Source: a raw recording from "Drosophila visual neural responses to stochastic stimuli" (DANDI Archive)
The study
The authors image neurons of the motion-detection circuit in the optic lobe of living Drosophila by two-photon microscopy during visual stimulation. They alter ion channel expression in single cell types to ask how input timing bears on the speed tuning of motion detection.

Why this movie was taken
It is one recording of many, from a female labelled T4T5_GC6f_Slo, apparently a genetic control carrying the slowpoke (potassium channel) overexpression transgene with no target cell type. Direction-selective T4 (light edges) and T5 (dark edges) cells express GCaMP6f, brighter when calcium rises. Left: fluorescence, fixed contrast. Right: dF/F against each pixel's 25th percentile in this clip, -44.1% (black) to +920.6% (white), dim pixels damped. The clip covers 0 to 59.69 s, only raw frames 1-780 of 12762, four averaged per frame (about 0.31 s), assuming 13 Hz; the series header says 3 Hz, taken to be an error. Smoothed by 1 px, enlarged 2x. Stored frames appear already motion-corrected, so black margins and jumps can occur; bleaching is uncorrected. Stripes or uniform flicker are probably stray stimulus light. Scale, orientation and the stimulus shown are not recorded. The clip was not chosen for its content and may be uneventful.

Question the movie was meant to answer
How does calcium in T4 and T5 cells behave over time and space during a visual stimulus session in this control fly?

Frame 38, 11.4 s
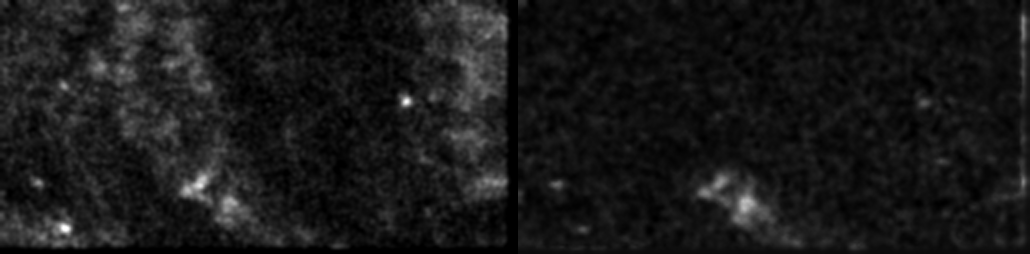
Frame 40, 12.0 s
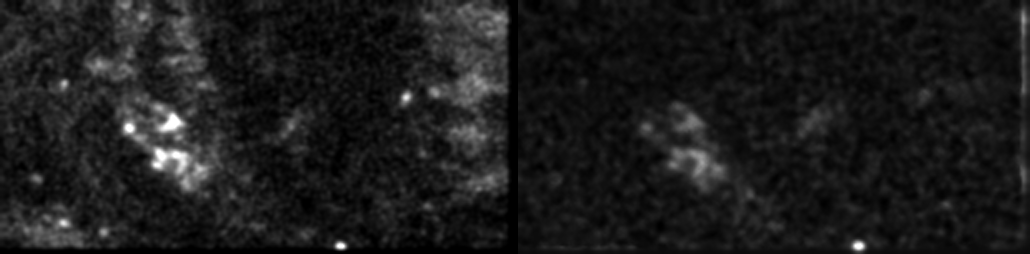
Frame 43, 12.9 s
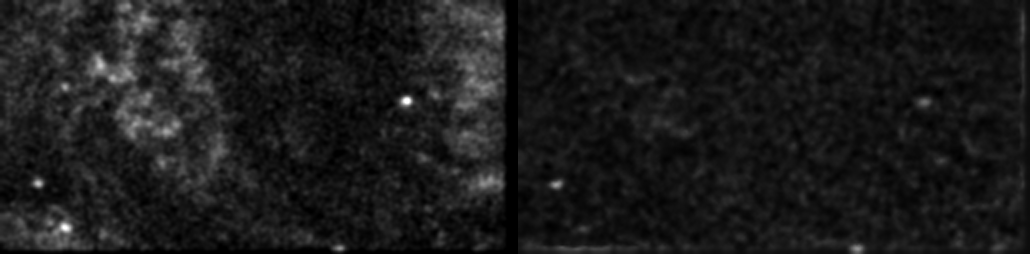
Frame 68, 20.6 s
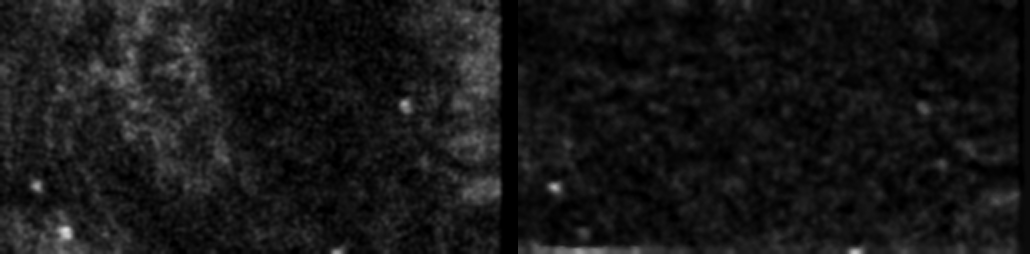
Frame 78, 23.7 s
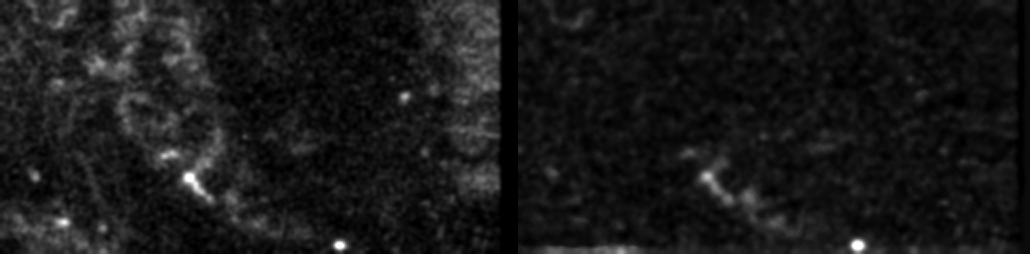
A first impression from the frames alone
Opposite wave directions keep to separate parallel bands of neurites. Seen: waves running margin to tip to far side (about 10.8-13.8, 22.8-25.5 and from 58.8 s) light the inner groups and leave the dark-zone flank almost unlit. Waves running flank to tip to margin (33.2-34.8 s, more weakly 45.2-47.1 s) light the flank while the inner ring stays near baseline. The two bands share only the tip-margin end. Known: adjacent lobula plate layers hold T4/T5 terminals with opposite preferred directions. Inference: the two bands are two such layers, imaged without any layer marker and separable by wave direction alone.

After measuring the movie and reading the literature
Opposite motion directions light separate parallel nerve layers
In this fly, waves of activity running one way lit one strip of motion-detecting nerve fibres and waves running back lit the strip beside it, as expected if each strip is one of the known direction layers of the fly's visual brain.

What cannot be tested comes first: the file has no stimulus log, layer marker or scale and holds one pass of each complete wave, so layer identity and motion axis remain inferences.

T4 and T5 cells report the direction of local motion, and their endings are sorted so that each lobula plate layer carries one direction. The first reader saw calcium waves running one way along an inner strip and the other way along a flanking strip, and guessed two such layers. In this fly the pixels agree for 5 of 5 waves. The four complete waves have clear orders within their own strips (rho -0.94, -0.89, +0.93, +0.91). With strips drawn only from the first and third waves, the other same-order waves light the inner strip (0.60 against 0.04 of pixels, and 0.35 against 0.01), while the weak fourth wave prefers the flank less cleanly (0.33 against 0.12). The index from one wave pair predicts that from the other (r 0.87, shift-null p 0.003), also without registration. One detail is wrong: the strips approach at the margin but do not merge.

Some measurements go the other way. The weak wave's overlap with the second wave is about chance (0.12 against 0.14), and their peak maps do not anticorrelate. Among five other movies the index test is clear in two, including one fly with altered Mi1 cells, weak in one, not significant in one and impossible in one. The weak movie lacks the offset between the first and third waves, and one clear movie shows same-direction offsets as large as opposite-direction ones.

Five of six movies respond in the same four time windows, and stray light is higher after the first and third waves and lower after the second and fourth. The simplest reading is a light then a dark edge one way, then both the other way, in 12 s epochs. This is inferred, but it argues against spontaneous waves, and against a split by edge polarity. Drift is unlikely because the inner strip returns after the flank has responded.

Frame averaging and smoothing could blur the border but not reverse an order; the short excerpt only prevents trial averaging.

The result is textbook. Direction-pure layers in pixel maps of T4/T5 endings are in PMC5582866, and nearly the same measurement with GCaMP6f and moving edges is in PMC8769539. The dataset's paper could not be opened. Nothing biological is left as new; what remains is that an unlabelled minute of recording shows the split.

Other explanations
1. Drift or registration (under 2%): the inner band returns (B, F) before and after the flank waves; the result stands without registration (r 0.83); shifts at most 9 px against 38 px.
2. Edge polarity (T4 vs T5) instead of direction (under 4%): by stray light A and C share polarity but not band; A and B share band but not polarity. Polarity itself is inferred.
3. Spontaneous waves (under 1%): five of six movies respond in the same four windows.
4. Stray light (under 1%): about 15 units and diffuse, against local signals of hundreds.
5. Not layers but neighbouring structures, such as axon bundles or dendrites of another neuropil (about 10%): not excluded without a marker; fibre-like stripes in rec_15983193 also carry the index.
6. Bands seeing different parts of the field (under 3%): both are swept along the same axis over the same length.
Processing: averaging four frames (0.31 s) limits timing but cannot reverse an order lasting 6-10 frames; smoothing and 2x enlargement blur the border, so they would hide separation, not make it; the dF/F panel was not used for measurement. Fixed-contrast clipping caps peaks and would shrink the index. Excerpting leaves one pass each, so trial variability cannot be judged.

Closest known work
Nearest: PMC5582866 (opened). Text and Fig. 4 caption: pixelwise preferred-direction maps in the lobula plate, near-uniform direction within each layer, four peaks 90 degrees apart, direction selectivity per layer for gratings and for ON and OFF edges. Same: parallel direction-pure bands. Differs: known stimulus, all four layers, GCaMP5.
PMC8769539 (opened): GCaMP6f in T4/T5 terminals, ON and OFF edges; layer A front-to-back, B back-to-front; pixels grouped by layer, direction and contrast indices and timing. Same: nearly the same measurement. Differs: known stimulus, many planes.
PMC5047565 (opened): cardinal gratings activate specific sublayers. Differs: gratings.
PMC5737883 (opened): layer 3 line; background only.
Maisak et al. 2013, the original map, is cited there; not opened.
Left as new: nothing biological; only that an unlabelled minute shows the split.

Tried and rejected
A registration script failed and a multi-movie script gave no output; both redone. The block shuffle ignores spatial smoothness and was replaced by a toroidal-shift null, which removed rec_15983117 from the repeats (p 0.083). Whole-box slope for E (rho 0.23) mixes in weak far-side pixels; within the flank it is 0.91, a selected set. A PCA band axis is not meaningful in rec_15983193, where nearly the whole field is active; its contrary offsets are still reported. The shared tip-margin claim was rejected.

